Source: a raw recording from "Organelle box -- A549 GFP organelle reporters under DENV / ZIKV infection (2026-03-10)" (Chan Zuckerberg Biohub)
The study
Live A549 human lung adenocarcinoma cells, each well carrying one GFP-tagged organelle marker (NPM1, H2BC21, ACTB, SLC3A2 or G3BP1), were imaged in 3D every 6 h on a spinning-disk confocal in two uninfected wells, a Dengue-virus well and a Zika-virus well.

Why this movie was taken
It is one field of many in a collection following organelles during infection, not chosen for what it shows. For this marker there are 16 Zika fields (well D2), 16 Dengue fields (C2) and 31 uninfected fields (A2, B2). This is a Zika field. Left panel: GFP-H2BC21, marking chromatin, as a maximum projection that may not span the cells' whole depth, at gamma 0.7 with fixed contrast; the brightest parts can saturate. Right panel: label-free phase of the same field, one plane, reconstructed from brightfield. Scale 0.353 µm per pixel. Only 4 frames, at 0, 6, 12 and 18 h after the first; filming began a few hours after virus was added, exact delay and dose not given. No channel reports which cells are infected. Cells can move, divide or detach unseen between frames. Bleaching, drift and focus are uncorrected; fields of one well may overlap and are not independent replicates.

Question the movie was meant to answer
What, if anything, changes in chromatin, nuclear shape, cell number and cell form over 18 h in a Zika-exposed well, and does it differ from uninfected fields?

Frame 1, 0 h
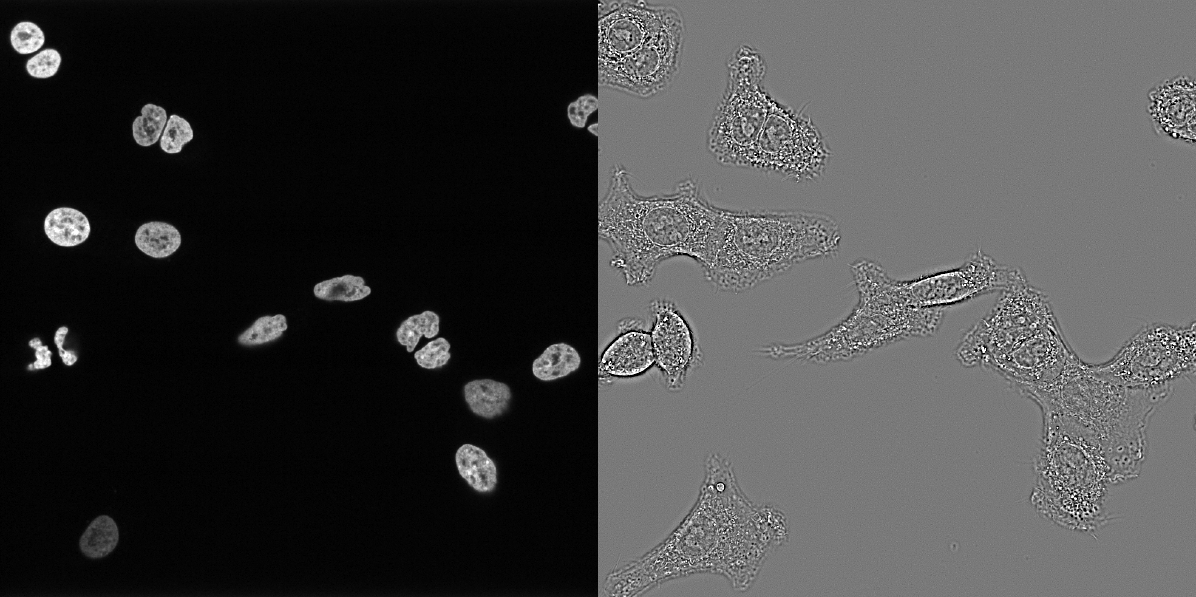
A549 cells are epithelial-like lung tumour cells that crawl, adhere to one another and divide roughly once a day in culture. GFP-H2BC21 is a core histone built into nucleosomes, so it traces DNA packing: nucleoli appear as dark gaps, denser chromatin as bright patches, and mitotic chromosomes as compact masses. Zika virus copies its RNA on remodelled ER membranes in the cytoplasm, so any effect on chromatin would probably be indirect, through stress, cell-cycle disturbance, nuclear deformation by the swollen ER, or death.

A few hours after virus was added, the population looks alive and proliferating. About 18 nuclei are in view, mostly in interphase with intact outlines and clear nucleoli, inside spread, sparse cells with lamellae and long tails. Two adjoining rounded cells each hold compact, lobed, bright chromatin without visible nucleoli. They are most likely daughters just out of mitosis, their chromatin not yet decondensed; early apoptosis is less likely given their matched pairing and smooth outlines, and the next frame may help decide.

Several neighbouring nuclei are notched or kidney-shaped, which is common in A549 and cannot be assigned to infection. Brightness differences between nuclei probably reflect reporter level and DNA content more than compaction. Nothing here identifies an infected cell.

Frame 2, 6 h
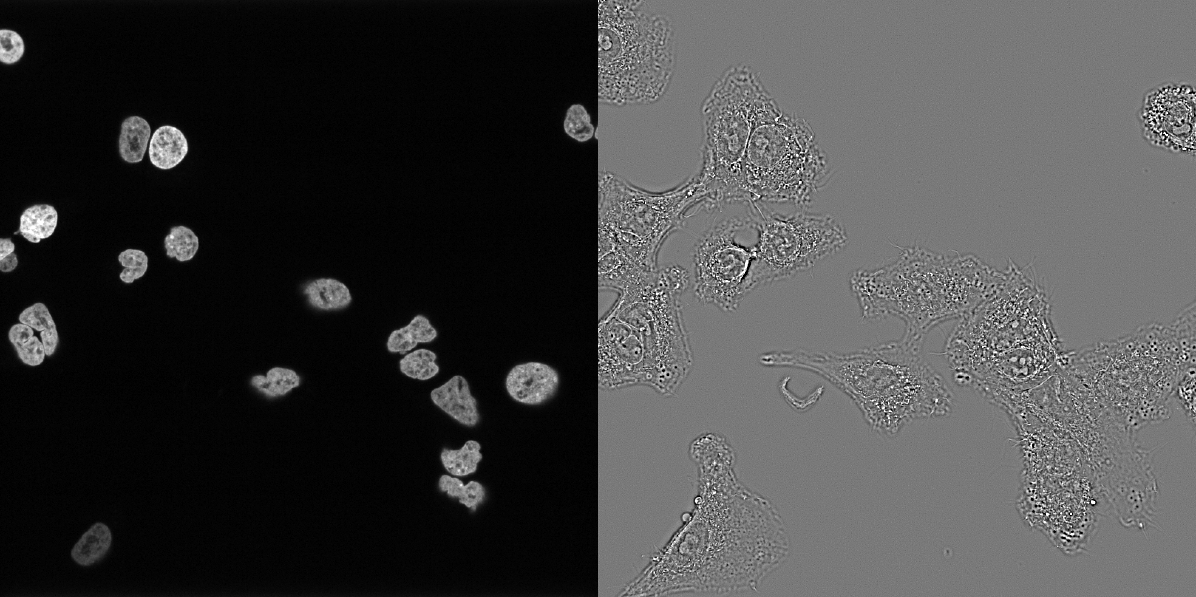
The population keeps dividing, and recently divided cells are rebuilding interphase nuclei. The two rounded cells at the left edge have spread, and their nuclei have swollen, regained dark nucleoli and lost their bright compaction. This supports mitotic exit and argues against apoptosis. The nuclei remain curved and lobed, probably because the envelope resealed around an irregular chromosome mass; one sister's chromatin was already dumbbell-shaped at 0 h.

Two further divisions probably happened unseen. Two small nuclei in small adjoining cells now sit near where one oval nucleus was, and two lobed nuclei have replaced the single large one at the bottom of the right-hand cluster. The notched upper pair has become smoother, so indentation can be transient here. One of that pair has grown from about 125 to 180 µm² with about 1.5 times the H2BC21 signal, as expected if it is replicating DNA and adding histone.

The brightest left-hand nucleus, smooth at 0 h, now carries a small bleb and a thin projection toward nuclei at the field edge. Its H2BC21 content has not halved, so it probably did not divide in between.

The tailed central cell still trails a long tail, and its nucleus already has a small side lobe. About 20 nuclei are in view, although border crossings affect that count. No chromatin fragmentation is evident. Cycling continues in this exposed well, but these dividers may be uninfected.

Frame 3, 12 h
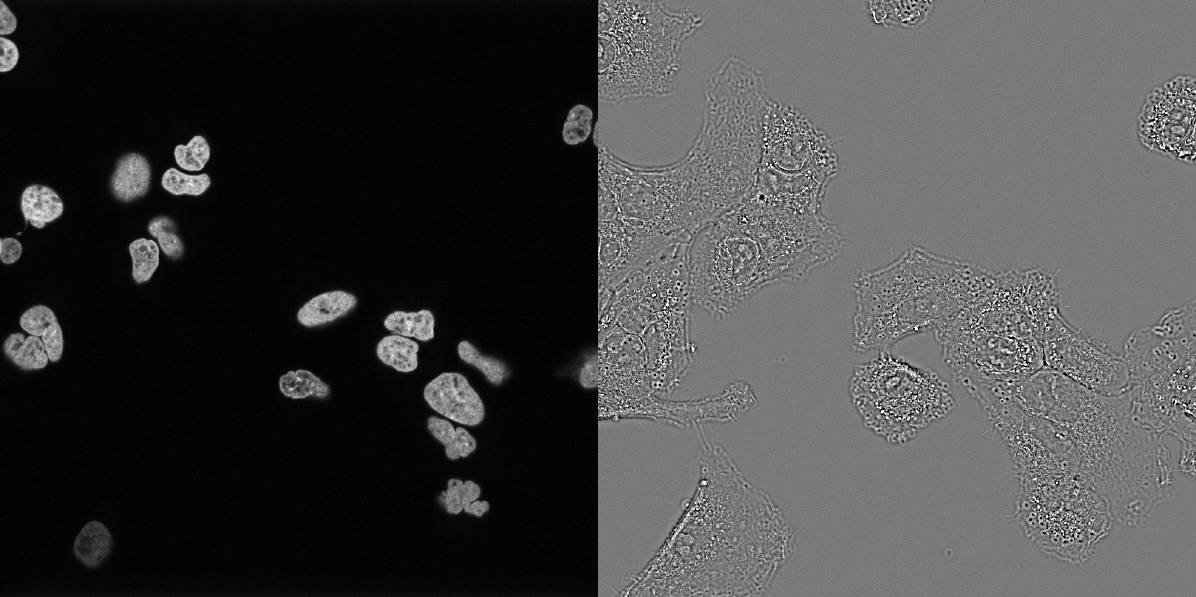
Cycling continues, while one cell now looks different. In the upper left, two smaller, indented nuclei face each other where the bright round nucleus was. That nucleus had enlarged by 6 h, so it probably replicated its DNA and then divided unseen, though I can't see a clear border between daughters. The pair below is only about a tenth larger than at 6 h, with one nucleus out of focus, so post-mitotic growth there is modest.

The central cell has pulled in its long tail and become compact and granular. Its nucleus, already side-lobed at 6 h, is wrinkled, with coarse bright strands around wider dark gaps. H2BC21 is therefore less evenly distributed, without fragmentation. Stress or early cytopathic effect is possible, but so are tail retraction during crawling or approaching mitosis.

The bright left-hand nucleus keeps its bleb, and its thread now reaches further toward the small edge nucleus, with a tiny separate H2BC21-positive spot between them. A chromatin bridge from faulty segregation is possible, but the nucleus was smooth at 0 h and shows no sign of dividing since. Chromatin pushed out through a weak envelope during interphase, which can form a thin stalk with a micronucleus in cultured cells (PMC3206950), fits at least as well.

Several right-cluster nuclei remain deeply lobed, and one there has swollen to nearly 300 µm², the largest in view, possibly before division. About 23 nuclei are visible, with no sign of widespread loss.

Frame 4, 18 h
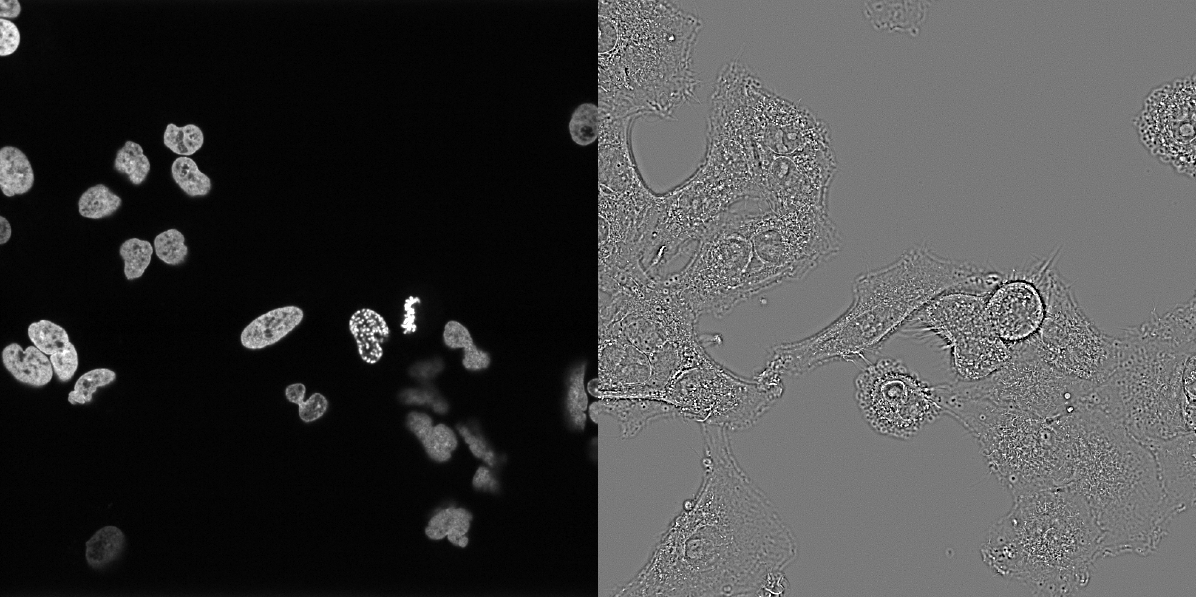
Division continues, now caught directly: in the upper right cluster, one cell has rounded up and aligned its chromosomes into a compact metaphase plate seen edge-on. Beside it, in a cell still flat, chromatin has condensed into many bright clumps, many along the rim, within a still kidney-shaped nucleus. This is most likely prophase, with the envelope not yet dismantled; the nucleus is larger than either neighbour was at 12 h, which argues against apoptotic shrinkage without excluding it. Two apposed nuclei of near-equal area and H2BC21 content sat here at 12 h, so these may be sisters cycling nearly in step. At upper left, two smaller nuclei probably descend from the single oval one.

The central cell remains compact and granular, and now touches its neighbours again. Its nucleus has pinched further into two unequal lobes with rim-weighted H2BC21, which weakens my approaching-mitosis idea. Cytoplasmic pressure from remodelled ER could do this, as could stress or an abnormality older than the compaction, since a lobe was already present at 6 h.

The bleb-bearing nucleus now straddles the field border on the side that carried its thread, so whether the thread broke or persists cannot be told. At lower left a cell has crawled in, bringing an indented nucleus, so migration as well as division adds nuclei. In the right cluster the very large nucleus is gone and several dim, out-of-focus bodies lie near its site; it may have divided, but their shapes cannot be read. There is no obvious cell loss, and with no infection marker nothing here is attributable to Zika.

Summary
A549 cells cycle while crawling and adhering to neighbours, and H2BC21 in nucleosomes reports how their DNA is packed. At 0 h two rounded sister cells held compact, lobed chromatin. By 6 h they had spread and nucleoli had reappeared, as expected after mitosis. Further divisions probably occurred unseen before 6, 12 and 18 h, inferred from smaller paired nuclei replacing single ones; one nucleus first grew from about 125 to 180 µm² with more H2BC21, then was replaced by two. At 18 h one rounded cell held a metaphase plate, beside a cell with clumped chromatin, most likely in prophase. Visible nuclei rose from about 18 to 27-30, through division and migration across the borders, and cells spread from about a quarter to nearly half of the field. Many nuclei were notched or lobed, though one pair smoothed between 0 and 6 h. One central cell behaved differently. It had a long tail at 0 and 6 h, with a side lobe on its nucleus by 6 h, was compact and granular with coarse chromatin at 12 h, and had a deeply two-lobed nucleus with rim-weighted chromatin at 18 h. No widespread death was visible.

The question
Partly. Chromatin mostly followed the cell cycle. By one automated count, nuclei rose 1.4-fold here, 1.4- to 1.5-fold in two other Zika fields and 1.4- to 1.7-fold in three uninfected fields, so growth looks alike. Clumped, prophase-like nuclei, compact granular cells and notched or lobed nuclei also occur in uninfected fields. Nuclear lobing did seem to rise: among reasonably focused, separable nuclei, clearly concave outlines went from 1 of 11 to 5 of 14 here (7 of 13 at 12 h). Pooled, the three Zika fields went from 3 of 45 to 23 of 72, and the three uninfected fields from 10 of 64 to 18 of 88. This is a hint only: outlines include fresh daughters, a prophase nucleus and soft-focus nuclei, one uninfected field went the other way, fields of a well are not independent, and Zika is a single well. The central cell is the best candidate for a cytopathic change, but it is one cell of unknown infection status. The absence of broad death is not evidence of no infection: wild-type A549 cultures kept their confluency for 6 days after low-dose Zika in one study (PMC7349056). All fields and independent wells, scored blind, would be needed.

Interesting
1. The central cell's tail retraction and granularity appeared together at 12 h, but its nuclear lobe came first and then deepened. In other A549 work, Zika replication vesicles clustered on one side of the nucleus in about 80% of infected cells by 24 h (PMC13288479); that such a mass would pinch the nucleus is my inference. Stress or an older abnormality would also fit, and in one uninfected field a compact, granular cell with a knobbly nucleus at 0 h later spread again. Confidence in the change is fairly high; in a viral cause, low. Test by staining this cell type for viral NS3 or double-stranded RNA, ER and lamin after live imaging.

2. The metaphase cell and its probable prophase neighbour may be sisters that kept nearly equal cycle times: two apposed nuclei occupied that site from 0 to 12 h and matched in area and H2BC21 content at 12 h. Confidence is moderate; apoptosis of the clumped nucleus is unlikely but not excluded. Test with 5 to 10 min imaging, lineage tracking, phospho-H3 and cleaved caspase-3.

3. A nucleus that was smooth at 0 h had a bleb and thread at 6 h, and a longer thread with a separate chromatin spot at 12 h, without evidence of dividing. Interphase chromatin herniation fits at least as well as a segregation bridge; its fate at 18 h lies outside the field. Separately, the early sisters' chromatin later looked like three bodies, perhaps because one sister's dumbbell-shaped chromosomes resealed as two lobes. Confidence is low to moderate. Test with full z-stacks, lamin and BAF staining, frequent imaging, and bridge and micronucleus frequencies in infected versus control wells.

